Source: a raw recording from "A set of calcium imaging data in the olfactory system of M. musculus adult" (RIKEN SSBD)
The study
The collection is in vivo two-photon GCaMP imaging of the adult mouse olfactory system: sensory neuron cell bodies, their axon terminals in olfactory bulb glomeruli, and mitral/tufted (M/T) cells. It compares activity during nasal airflow and during odors at several dilutions.

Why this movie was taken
It is one trial of many (field posterior2, airflow rate 200, probably mL/min, trial 4); the same field was also recorded at rates 50, 100 and 300. It shows M/T cell dendrites in glomeruli; the GCaMP variant is not recorded. Both panels show the same 509 x 509 µm field (1.99 µm per pixel). Left: fluorescence in gray, fixed contrast, lightly smoothed. Right: dF/F against the mean of 0-9 s, blurred by 4 µm: black no change, red +30%, yellow +80%, white +150% or more, blue -25%, cyan -50%. There are 104 frames, 0.429 s apart, as a 3-frame running mean, from 0.0 to 44.2 s. Stimulus times are not recorded; onset near 13 s is only inferred from sampled trials of the series, and the end is unknown. There is no motion or bleaching correction, and detector offset is not subtracted. Single sniffs cannot be resolved; fast flicker or banding may be aliasing.

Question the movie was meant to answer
Does fluorescence in M/T cell dendrites change during nasal airflow, and if so where, when, in which direction and for how long?

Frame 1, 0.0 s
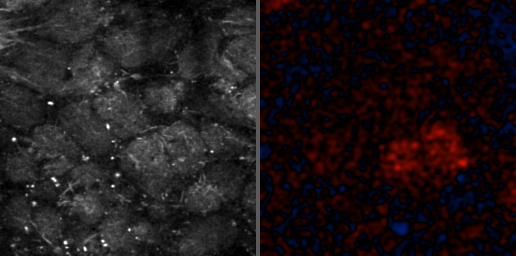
The mitral and tufted cells of the olfactory bulb send apical dendrites into glomeruli, where they branch into tufts and receive glutamate from sensory axons. Each rounded patch of GCaMP-labelled neuropil here is probably one glomerulus, crossed by brighter dendrites and separated by dimmer borders that should hold the periglomerular cell bodies. In other work, all sensory axons entering a glomerulus carry the same odorant receptor, so its tufts act as one input channel. Tuft calcium rises through synaptic input and back-propagating spikes, while periglomerular and short-axon cells inhibit the tufts and sensory terminals. Sensory neurons also respond to mechanical force, and airflow without odor excites the bulb broadly (PMC12506969), so airflow alone can drive or, through inhibition, suppress a glomerulus. The trial asks which channels it moves, and in which direction.

Airflow has probably not started, yet the bulb is not silent. Two adjoining glomeruli just below the centre of the field hold calcium about 10% above their own 0–9 s mean, up to 15–20% in spots, while most others sit near theirs. Because the rise fills these two neuropils and largely stops at their edges, it probably reflects channel-specific ongoing activity, perhaps breathing-driven or intrinsic bursting of the tufts. The other trials of this field that I compared begin without it, which fits a spontaneous event.

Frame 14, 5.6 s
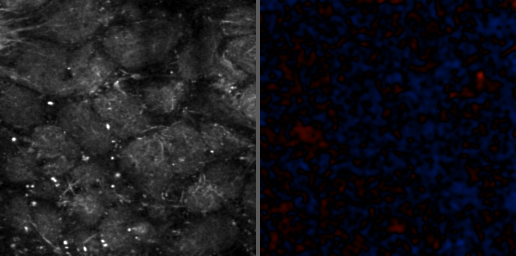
The tufts of the two active glomeruli had nearly returned to their mean calcium by 0.9 s and have not risen again in the frames seen since. The 0.0 s signal therefore looks like the tail of a brief spontaneous burst rather than sustained ongoing activity, and a drive repeating with each breath now seems less likely, although undersampling could hide one.

Other channels take brief turns. One glomerulus at the right edge rises weakly at 1.7 s, and the one just above it rises from 2.6 s to about 12% at 3.0 s, then is back near its mean by 3.9 s. Such separate timing suggests local tuft bursting or uneven sensory input, rather than one bulb-wide drive. A small glomerulus near the lower edge instead moves slowly from about 8% below its mean to about 5% above it; slow input or a small focus shift could explain that.

At 5.6 s much of the field sits slightly below its mean, too faintly and diffusely to call inhibition. These spontaneous events set the background against which any airflow response must be judged.

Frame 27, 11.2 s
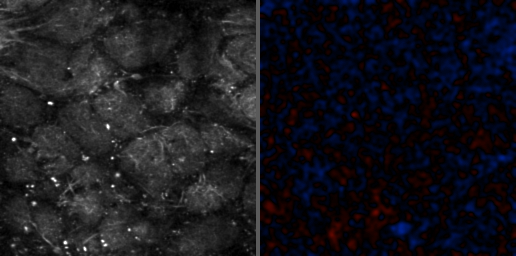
Mitral and tufted tufts are still active one glomerulus at a time, with no coordinated change that would mark airflow arriving. The compact glomerulus just above and right of the centre rises weakly, by about 5%, at 7.3 s, is near its mean at 8.6 and 9.4 s, rises by about 3% at 10.3 s and is quiet by 11.2 s. Repeated brief calcium rises filling one neuropil suggest its tufts burst together, probably through shared sensory input or local dendritic coupling, though the second is close to the noise. Part of a glomerulus near the top takes a separate, equally weak turn at 9.4 s.

The small glomerulus near the lower edge behaves differently. It stays slightly above its mean to 8.6 s, falls below it by 9.4 s, and remains roughly 10% low. Its nearest neighbours do not fall with it, which makes a field-wide focus shift less likely, though local movement remains possible. Waning excitation or slow periglomerular inhibition could explain the drop. Because it begins before the inferred onset, it should not be counted as airflow suppression.

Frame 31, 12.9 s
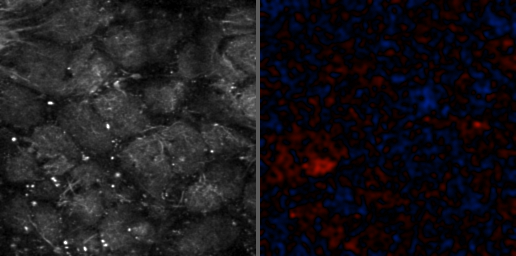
Mitral and tufted tufts in one glomerulus left of centre have begun a calcium rise that could be the first airflow response, but it is still no larger than the earlier spontaneous events. A compact patch in its lower part is near its mean at 12.0 s, rises to about 10% by 12.4 s, up to 15–17% in spots, and holds there at 12.9 s. The rest of that glomerulus and its left neighbour follow more weakly. The sharp patch suggests strong excitation of one group of tufts, or a separate small glomerulus pressed against the larger one. It has no counterpart at this moment in the other trials of this field that I compared, which favours a spontaneous event. The averaging over three frames blurs the onset by about one frame and dilutes the size.

The small glomerulus near the lower edge loses its deficit by 12.9 s, so its drop was a transient dip. The compact glomerulus above and right of the centre now dips by about 5%, perhaps early inhibition or the end of its own bursting.

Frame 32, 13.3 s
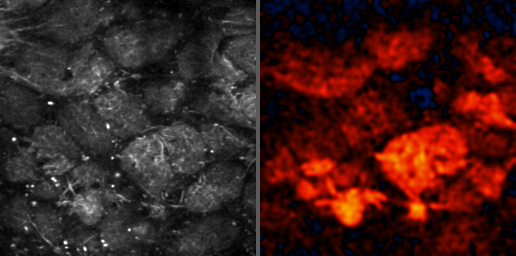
Airflow has probably reached the nose, because mitral and tufted tufts in many glomeruli gain calcium together within one 0.43 s step, unlike the earlier one-at-a-time bursts. The two adjoining glomeruli below the centre reach about 30–40%. A glomerulus to their lower left and a small knot of neuropil just beneath them reach about 50%, while glomeruli in the upper field rise by only about 10–20%. Shared timing suggests common sensory drive; uneven size suggests channels differ in sensitivity or inhibition. An arousal-linked sniff bout could look similar, but other trials of this field start the same rise in this same frame or the next, so it is locked to the stimulus. The dendrites leaving the lower-left glomerulus also brighten, consistent with excitation along their length.

The compact glomerulus above and right of the centre stays below its mean while its neighbours rise. Lateral inhibition may hold it down, but its dip came first. Such edges and opposite signs argue against focus drift alone.

The left-of-centre patch that rose at 12.4 s led the others, so its start was perhaps spontaneous. Averaging probably still understates the new rises.

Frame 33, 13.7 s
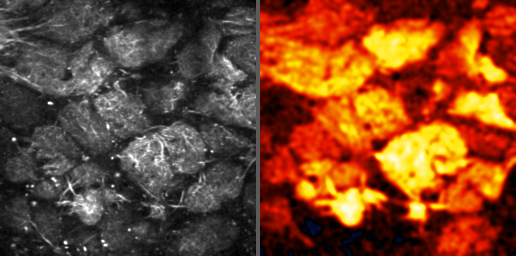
Airflow drive now recruits most of the glomeruli in view, and the mitral and tufted tufts that lagged at 13.3 s gain calcium as fast as the early responders. The upper-centre glomerulus climbs from about 17% to 85%, and the broad one to its left from about 10% to 60%. The early responders below the centre reach about 75–105%, and the core of the lower-left glomerulus exceeds 120%. Staggered rises probably reflect differing sensory input strength or latency. Recurrent excitation among the tufts is a less likely amplifier, because slice recordings found strong periglomerular feedback but little tuft-to-tuft excitation (PMC8664379). Frame averaging smears the exact delays.

Recruitment is selective. The left-edge glomerulus stays near its mean right beside the broad active one, and the small lower-edge glomerulus hardly moves. Those channels may receive weak input or strong periglomerular inhibition, and their sharp borders argue against a general brightness change.

The compact glomerulus above and right of the centre loses its dip and rises to about 10%, more at its right side. Sustained lateral inhibition there now looks less likely, although its weak response could still reflect some inhibition.

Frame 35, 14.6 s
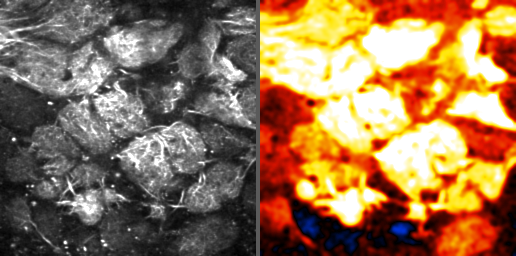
Airflow drive is at or near its peak, and mitral and tufted tufts now differ in whether they are still gaining. The upper-centre glomerulus, the lower-left core and the strip and wedge near the right edge approach about 150%, where the map saturates and hides further gain. The pair left of centre and the broad upper-left glomeruli largely catch up, gaining another 20–35% since 14.2 s, so their lag was probably slower or weaker input rather than exclusion. The pair below the centre has stopped climbing, at about 110–145%. The small knot beneath it peaked at 14.2 s and is already falling, from about 140% to 120%, as are several weak responders on the left, perhaps because inhibition or sensory adaptation already outweighs their drive.

A suppressed group now emerges along the lower edge. The small glomerulus below and left of the lower-left one falls to about 7% below its mean and the small lower-edge one to about 13% below. Periglomerular or short-axon inhibition from excited neighbours could cause this, as could lost tonic input or local movement.

Dim borders and weak channels also rise modestly, which may partly be out-of-focus light from active neuropil.

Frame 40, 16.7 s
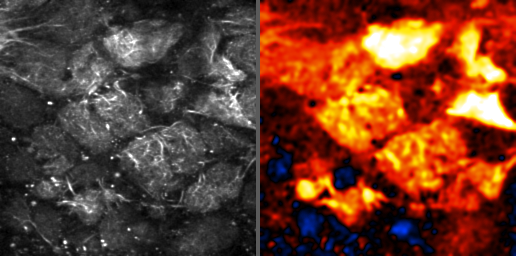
Mitral and tufted tufts are losing their common drive, and glomeruli now separate by how long they stay excited. The knot beneath the central pair and the uppermost left glomerulus drop fastest, to about 15–20% by 16.7 s. The broad upper-left glomeruli fall from about 135% to 40%, and the central pair to about 40–60%. The upper-centre glomerulus and the wedge-shaped one at the right edge stay near 135%. Sensory adaptation, growing inhibition or the end of airflow could all cause the decline. Slow GCaMP decay must stretch it, but probably cannot alone explain such different persistence.

Two channels reverse sign after an early, brief response: a left-edge glomerulus falls from its 14.2 s peak of about 30% to below its mean by 16.3 s, and one just above the lower-left glomerulus from about 75% to slightly below its mean by 16.7 s. Delayed periglomerular inhibition or reduced tonic input could produce this undershoot. The lower-edge patches remain suppressed, by about 10–18%, as nearby excitation fades, so their low calcium outlasts the peak drive.

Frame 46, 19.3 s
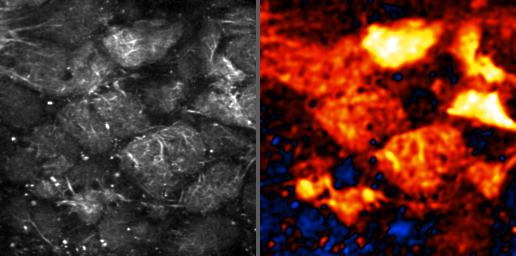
Mitral and tufted tufts regain a little calcium around 18.4–18.9 s before falling again, so drive during airflow comes in waves rather than simply decaying. The upper-centre glomerulus dips to about 125%, recovers to 133% at 18.4 s and drops to 116% by 19.3 s; the lower-left core rises from about 42% to 54% and the left member of the pair left of centre from about 58% to 63%. Then the pair left of centre falls to about 30–45% and the pair below the centre to about 30–47%. Other trials at the same airflow rate show the wave at nearly the same time, so it probably follows the stimulus or a rhythm locked to it, possibly aliased by the slow scan, rather than a chance sniff bout. The upper-centre glomerulus and right-edge wedge still hold above 110%, roughly five seconds after the peak, so these channels likely receive more sustained input or weaker inhibition.

Weak channels meanwhile lose their response. The glomerulus between the wedge and the central pair returns to its mean by 17.6 s, and the compact one above and right of the centre by 19.3 s. The lower-left corner glomerulus goes from about 30% at the peak to slightly negative. The tissue shifts sideways by only 1–2 µm during this period, too little to explain whole-glomerulus changes, though depth drift is unmeasured.

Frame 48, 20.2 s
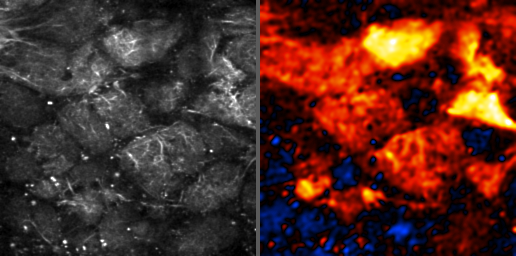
Mitral and tufted tufts lose calcium faster again, and the loss now reaches the channels that had held out. The upper-centre glomerulus falls from about 116% to 95% and the right-edge wedge from about 114% to 93%, while the pair below the centre slips to roughly 20–35%. The lower-left glomerulus fades most, its core from about 50% to 20%, while small patches on either side stay higher, the left one near 70%. Sensory drive is probably weakening across channels. The other trials at this rate lose calcium at almost the same moment, so a chance pause in sniffing is unlikely; a fixed change in airflow, or a stimulus-locked rhythm aliased by the scan, fits better, with GCaMP decay smoothing the fall. The broad upper-left glomeruli barely change near 31%, so this is not a uniform brightness loss; they may have reached a plateau of weaker input.

Within the central pair, thick dendrites stay higher than the finer neuropil around them, perhaps because their spiking continues, or because unresponsive background dilutes the fine tufts more.

The glomerulus between the wedge and this pair becomes slightly negative, by about 4%, perhaps through persistent inhibition, although fading stray light could also expose it.

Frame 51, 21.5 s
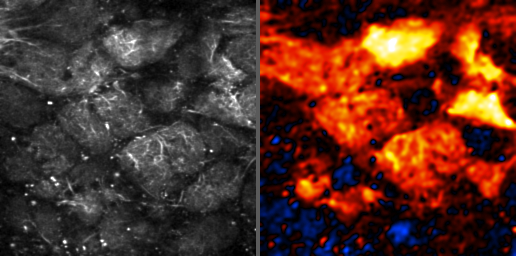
Mitral and tufted tufts partly regain calcium, so the loss at 20.2 s now looks more like a dip in drive than the end of the response. The pair below the centre recovers to about 30–47%, mostly after 20.6 s, the left member of the pair left of centre rises from about 31% to 47%, and the broad upper-left glomeruli gain more modestly. The upper-centre glomerulus also recovers, from about 95% to 108%. The other trials at this rate recover at 21–22 s too, so chance sniffing or a lasting off-response is unlikely; continuing airflow with a fluctuation fixed to the stimulus, perhaps an aliased rhythm, fits better.

The gain is uneven. Thick dendrites in the left member of the central pair rise furthest, to about 60–75%, suggesting local excitation or spiking there. The right-edge wedge changes little and the small knot beneath the pair regains only a few percent, so this is not a field-wide brightness gain. The lower-edge patches remain suppressed, and the glomerulus below the wedge stays slightly negative, despite their neighbours' recovery.

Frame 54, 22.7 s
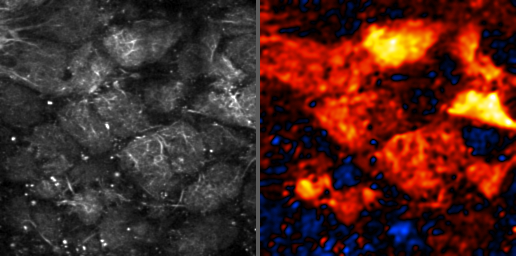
Mitral and tufted tufts lose the calcium they regained at 21.5 s, so that recovery was a swing of about a second or two, riding on the slow decline. The pair below the centre holds through 21.9 s, then slips to about 20–30% by 22.7 s, and its thick dendrites fall with the finer neuropil. Because the swing recurs at about the same time in other trials of this field, a fluctuation locked to the airflow fits better than a passing sniff bout.

Persistence now separates neighbours. The right member of the pair left of centre drops to about 19% while the left stays near 36%, so they probably receive different input or inhibition. The upper-centre glomerulus eases from about 108% to 80%, and the strip above the right-edge wedge from about 78% to 52%. The wedge falls least in proportion, from about 95% to 84%, pointing to more sustained drive there.

The glomerulus below the wedge becomes slightly more negative, to about 6% below its mean. With the wedge still strongly active, lateral inhibition remains plausible, though fading stray light could also unmask low calcium.

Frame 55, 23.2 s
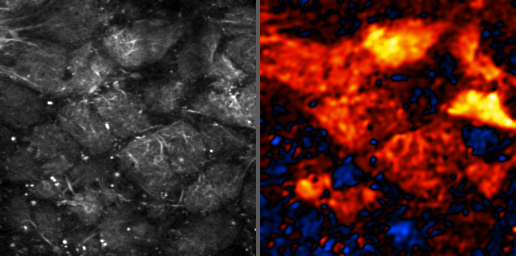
Mitral and tufted tufts in several glomeruli keep losing calcium, continuing the fall that ended the brief recovery. The pair below the centre slips to about 15–23%, while its thick dendrites stay near 32%, so the contrast between them remains. The dendrites may still be spiking as synaptic drive to the finer branches wanes, or unresponsive background may simply dilute the fine branches more.

The loss reaches distant channels at the same time: the wedge falls from about 84% to 74%, the upper-centre glomerulus from about 79% to 70%, and the glomerulus at the right below the wedge's suppressed neighbour from about 36% to 26%. The broad upper-left glomeruli do not join and hold near 28%. A common weakening of drive, including the start of airflow offset, is therefore possible, with slow GCaMP decay and the three-frame averaging hiding its first moments.

The glomerulus below the wedge stays about 7% below its mean, consistent with sustained inhibition or reduced tonic input.

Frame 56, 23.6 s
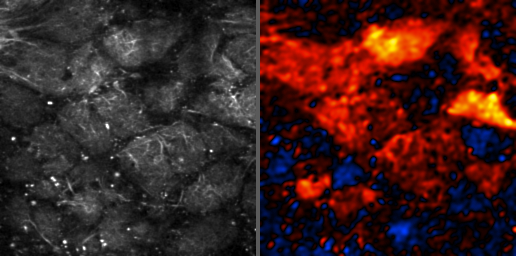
Mitral and tufted tufts now lose calcium steeply and together across distant channels, including the two that had held out longest. Within one step the right-edge wedge falls from roughly 74% to 52% and the upper-centre glomerulus from about 70% to 53%, and the strip above the wedge fades to about 35%. The pair below the centre drops to about 8–14%, and its thick dendrites fall too but stay higher. Airflow ending about ten seconds after the inferred onset could explain this common decline, and other trials at this rate fall at the same time. Another weak phase like that near 20.2 s is still possible; recovery or continued decay should separate these.

The glomerulus to the pair's lower right turns slightly negative, perhaps as inhibition outlasts excitation. The suppressed glomerulus below the wedge hardly deepens as the wedge dims, which weakens the fading-stray-light explanation and argues against a field-wide brightness loss.

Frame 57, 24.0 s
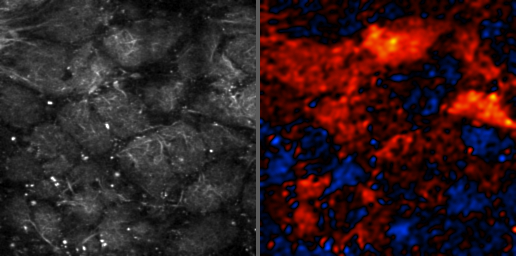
Mitral and tufted tufts keep losing calcium across distant channels, so continued decay, rather than recovery, now favours airflow having ended near 23 s. The same fall at this time in the other trials at this rate makes a chance lull in sniffing unlikely. The right-edge wedge falls to roughly 33% and the upper-centre glomerulus to about 35%, a loss of similar pace in the two most persistent channels. The pair below the centre is at about 4–7%, leaving its thick dendrites at about 11%.

Fading excitation uncovers low calcium elsewhere: the glomerulus to the pair's lower right falls to about 7% below its mean, and parts of the compact one above and right of the centre turn slightly negative. Inhibition outlasting sensory drive, or lost tonic input, could explain this.

One channel goes the other way. The small glomerulus below and left of the lower-left one, held about 7–10% below its mean through most of airflow and back near its mean at 23.6 s, rises to about 17%. Its switch from suppression to excitation just as the drive ends suggests release from inhibition or an off-response, and it switches at the same time in the other trials at this rate, so a chance burst is unlikely.

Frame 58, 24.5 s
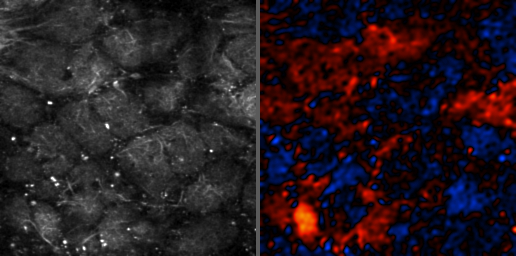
Mitral and tufted tufts of the airflow-excited channels are nearly back to baseline, while a local group near the lower edge switches on. The upper-centre glomerulus and the right-edge wedge fall to roughly 15%, so another step without recovery strengthens the case that airflow has ended, with averaging and GCaMP decay smoothing the fall.

The small glomerulus below and left of the lower-left one climbs to about 40–45%, filling its neuropil. Its left neighbour and the glomerulus below the lower-left one also rise, to about 10–13%. Because the small glomerulus and its left neighbour were suppressed late in airflow, release from inhibition with rebound firing is plausible, though an off-response in the sensory axons would look the same. The group switches on at this point in the other trials at this rate, so it belongs to the airflow response rather than to spontaneous bursting.

Elsewhere low calcium spreads: the glomerulus to the central pair's lower right reaches about 11% below its mean, and the compact one above and right of the centre stays slightly negative. Lasting inhibition or reduced tonic input could hold them down, so the same offset leaves different channels in opposite states.

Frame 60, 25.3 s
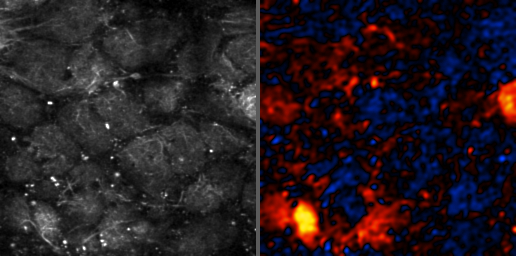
Mitral and tufted tufts enter a post-response phase in which a few separate channels switch on as the airflow response finishes fading. The small glomerulus below and left of the lower-left one climbs to about 70–77% by 25.3 s. Its left neighbour and the glomerulus below the lower-left one strengthen to about 19–24%, and one at the left edge rises to about 14%. These channels join in the other trials of this field as well, so they form a reproducible off-phase. Rebound after inhibition is plausible for those that were suppressed, but the left-edge glomerulus was not, so an off-response in the input is also possible.

The right-edge wedge splits: its outer part rises to about 50% with a sharp inner border, while the rest fades to near its mean. The wedge therefore probably contains two glomeruli; the outer one responded only briefly, to about 30%, at airflow onset.

The upper-centre glomerulus falls to about 5%, leaving a single curved dendrite slightly raised. The small lower-edge glomerulus, about 18% low during airflow, is back near its mean. The glomeruli below the wedge and to the central pair's lower right become less negative, so their inhibition, or loss of tonic input, may be lifting.

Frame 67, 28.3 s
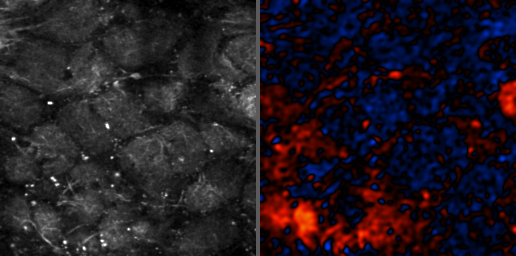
Mitral and tufted tufts in the late-active channels are fading at different rates, and their time courses repeat across other trials of this field, so this is a channel-specific off-phase of the airflow response rather than random bursting. The small glomerulus below and left of the lower-left one peaks at 25.3 s, then falls from about 75% to 38% at 28.3 s. The outer wedge glomerulus peaks near 60% at 25.7 s and declines to about 27%. In contrast, the small one's left neighbour holds near 20%, and activity spreads along the lower edge, where the small lower-edge glomerulus passes from suppression to about 15% above its mean by 27.0 s. These channels probably have longer-lasting rebound or input.

Another left-side glomerulus, below the left-edge one, joins late, reaching about 13% at 27.5 s before weakening.

The upper glomeruli lose their residual calcium and dip slightly negative, and the curved dendrite fades, so the airflow response there is over. A bright cell-body-like swelling on a thin process above the compact glomerulus brightens from about 25.7 s, to about 20%. It was not raised when sideways displacement of the tissue was largest, so one neuron firing is more likely than movement, though depth drift remains possible. The lower-left glomerulus's core, about 6% low, returns toward its mean.

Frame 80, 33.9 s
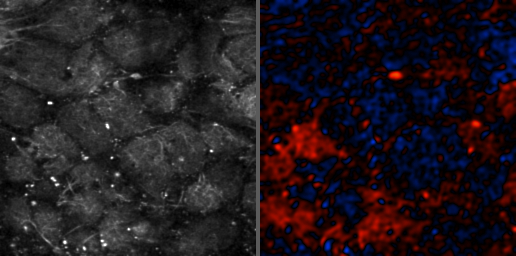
Mitral and tufted tufts keep a slow, uneven activity in a few channels on the left and along the lower edge, without a renewed field-wide drive. The small glomerulus below and left of the lower-left one decays to about 12% by 33.9 s, and the outer wedge glomerulus to about 10%. The left-side glomerulus that had weakened rises again from 30.0 s, to about 20%, and largely holds. Slow elevation here after airflow occurs in other trials too, but its finer rises do not recur at the same times, so local bursting or fluctuating input probably rides on a lasting off-phase.

The lower edge is most active around 30.9 s: the small lower-edge glomerulus reaches nearly 30% and the small glomerulus's left neighbour about 27%, then both fall to about 10–15%. The one below the lower-left glomerulus stays near 20% and fades mostly after 33.5 s. In the small lower-edge channel, strong suppression during airflow has thus given way to its highest calcium of the trial, as expected if release from inhibition leaves it more excitable. The core of the lower-left glomerulus stays within about 5% of its mean, too small a deficit to assign to inhibition.

The cell-body-like swelling stays raised, by about 30%, suggesting prolonged firing rather than one brief burst.

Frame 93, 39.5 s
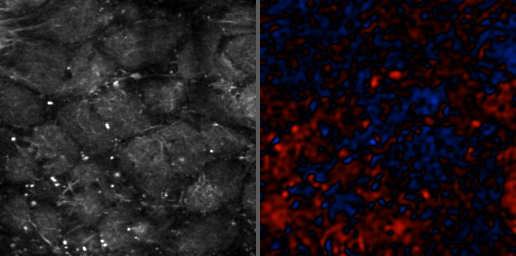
Mitral and tufted tufts keep fluctuating in a few glomeruli more than ten seconds after the inferred airflow offset, with no field-wide drive returning. The left-side glomerulus falls from about 17% to 6% within about a second, climbs back to about 13% by 38.6 s and fades again. The lower-left corner glomerulus reaches about 24% around 35.6–36.9 s, when this one is low, then drops to 10–13%. The alternation is not a consistent pattern in other trials of this field, so the two channels probably fluctuate independently on the raised calcium that follows airflow.

A glomerulus at the lower right edge, creeping upward since before this interval, gains further to about 12–16% and stays active, and the small lower-edge glomerulus rises again to about 16% by 37.8 s.

The lower-left glomerulus's core touches its mean around 35.6 s, while the corner glomerulus is active, then falls a few percent below it; lateral inhibition from that neighbour therefore has no support.

The cell-body-like swelling weakens slightly, and a spot beside it brightens by 39.5 s, through firing or small movement.

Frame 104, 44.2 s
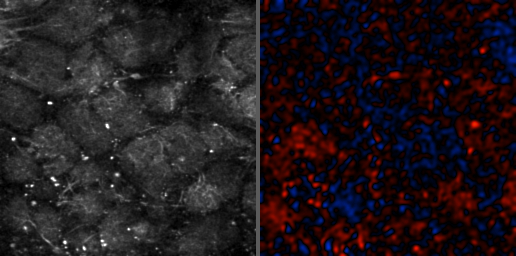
Mitral and tufted tufts end the recording in low, shifting activity, with no second field-wide response. The left-side glomerulus weakens to about 5% at 41.2 s, recovers to about 11% by 42.5 s and then eases. The small lower-edge glomerulus loses its rise by 42.0 s, while the lower-right-edge glomerulus holds near 10% to the end. The glomerulus to the central pair's lower right, negative just after offset, now sits about 5–7% above its mean, so its low state was reversible.

The lower-left glomerulus's core approaches its mean as the left-side glomerulus weakens at 41.2 s, then falls again as that channel recovers. The changes are only about 5%, and the other trials show little consistent opposition, so lateral inhibition between them is not established. Several unresponsive or recovered glomeruli end within about 2% of baseline, which leaves little room for bleaching.

Overall, airflow probably excited most channels from about 13.3 s, strongest near 14.6 s, with persistence differing between glomeruli, and the response faded by 25 s. Fewer channels fell, some of them switching to excitation at offset. The slow late activity largely repeats across trials and so probably belongs to the aftermath of airflow; its finer bursts cannot be assigned to it.

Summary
Mitral and tufted (M/T) cells branch into tufts inside glomeruli, where sensory axons excite them and local interneurons inhibit them; in other work each glomerulus carries one receptor's input. Here GCaMP in the tufts reports calcium from that balance. From 0 to about 12.9 s, single glomeruli or adjoining pairs showed brief events of about 5–12%, beginning with the pair below the centre. At 13.3 s most glomeruli gained calcium together, probably through airflow-driven sensory input, and many peaked near 14.6 s, some at or above 150%. The broad upper-left glomeruli then fell quickly, while the upper-centre glomerulus and right-edge wedge stayed near or above 90% until about 22 s. Brief partial recoveries came near 18.4 and 21.5 s. Distant channels declined together from about 23 s and most neared baseline by 24.5–25.3 s. Fewer channels fell below their mean during or after the response. Some of these, with a few others on the left, lower edge and outer wedge, switched on as airflow ended and faded slowly, with small local fluctuations, until 44.2 s.

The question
Largely answered. Tuft fluorescence clearly changes: most glomeruli in view rise between 12.9 and 13.7 s, peak near 14.6 s, and remain raised for about 3 to 12 s, depending on the glomerulus (compare 0.0, 13.7, 21.5 and 24.5 s). A minority go negative, by about 5–18%, including two small lower-edge glomeruli, one above the lower-left one and, weakly, one below the wedge (21.5 s). Saturation hides some peak sizes, and the unsubtracted detector offset makes all sizes somewhat low. Stimulus times are missing, but the other three trials at this rate start, swing and end at nearly the same times, which makes a chance arousal or sniff bout an unlikely cause. In the single trials compared, rate 300 sustained several channels more strongly, and rate 50 gave a response that mostly faded by about 17–18 s. The suppression of the lower-edge pair also repeats, so it is probably real, whereas the deficit below the wedge is weaker and less consistent. The tissue shifts sideways by 1–2 µm during airflow; depth drift is unmeasured and could still distort small changes.

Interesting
1. One small glomerulus below and left of the lower-left one is about 10% below its mean during airflow, then switches on as the others fade (24.5 s), reaching about 75% at 25.3 s. The same sequence occurs in the three other trials at this rate; at rate 50 it starts by about 19 s, as its neighbours' response fades. This could be rebound from inhibition or an off-response in its input. Confidence is high for the event, low for the mechanism. Blocking GABA receptors would test rebound, and imaging sensory terminals would test an off-response.

2. Excitation during airflow swings, with partial recoveries near 18.4 and 21.5 s that recur at almost the same times in the other trials at this rate. Drive may follow a fluctuation in the airflow or a stimulus-locked rhythm aliased by the slow scan. Confidence is high for the swings, low for the cause. Faster imaging with recorded airflow and breathing would separate these.

3. Within the central pair, thick dendrites keep more calcium than fine neuropil as the response fades (about 20–24 s). Spiking may outlast synaptic drive, but unresponsive background could dilute the fine signal. Confidence is moderate for the difference, low for the mechanism. Sparse labelling with simultaneous somatic recording would test it.

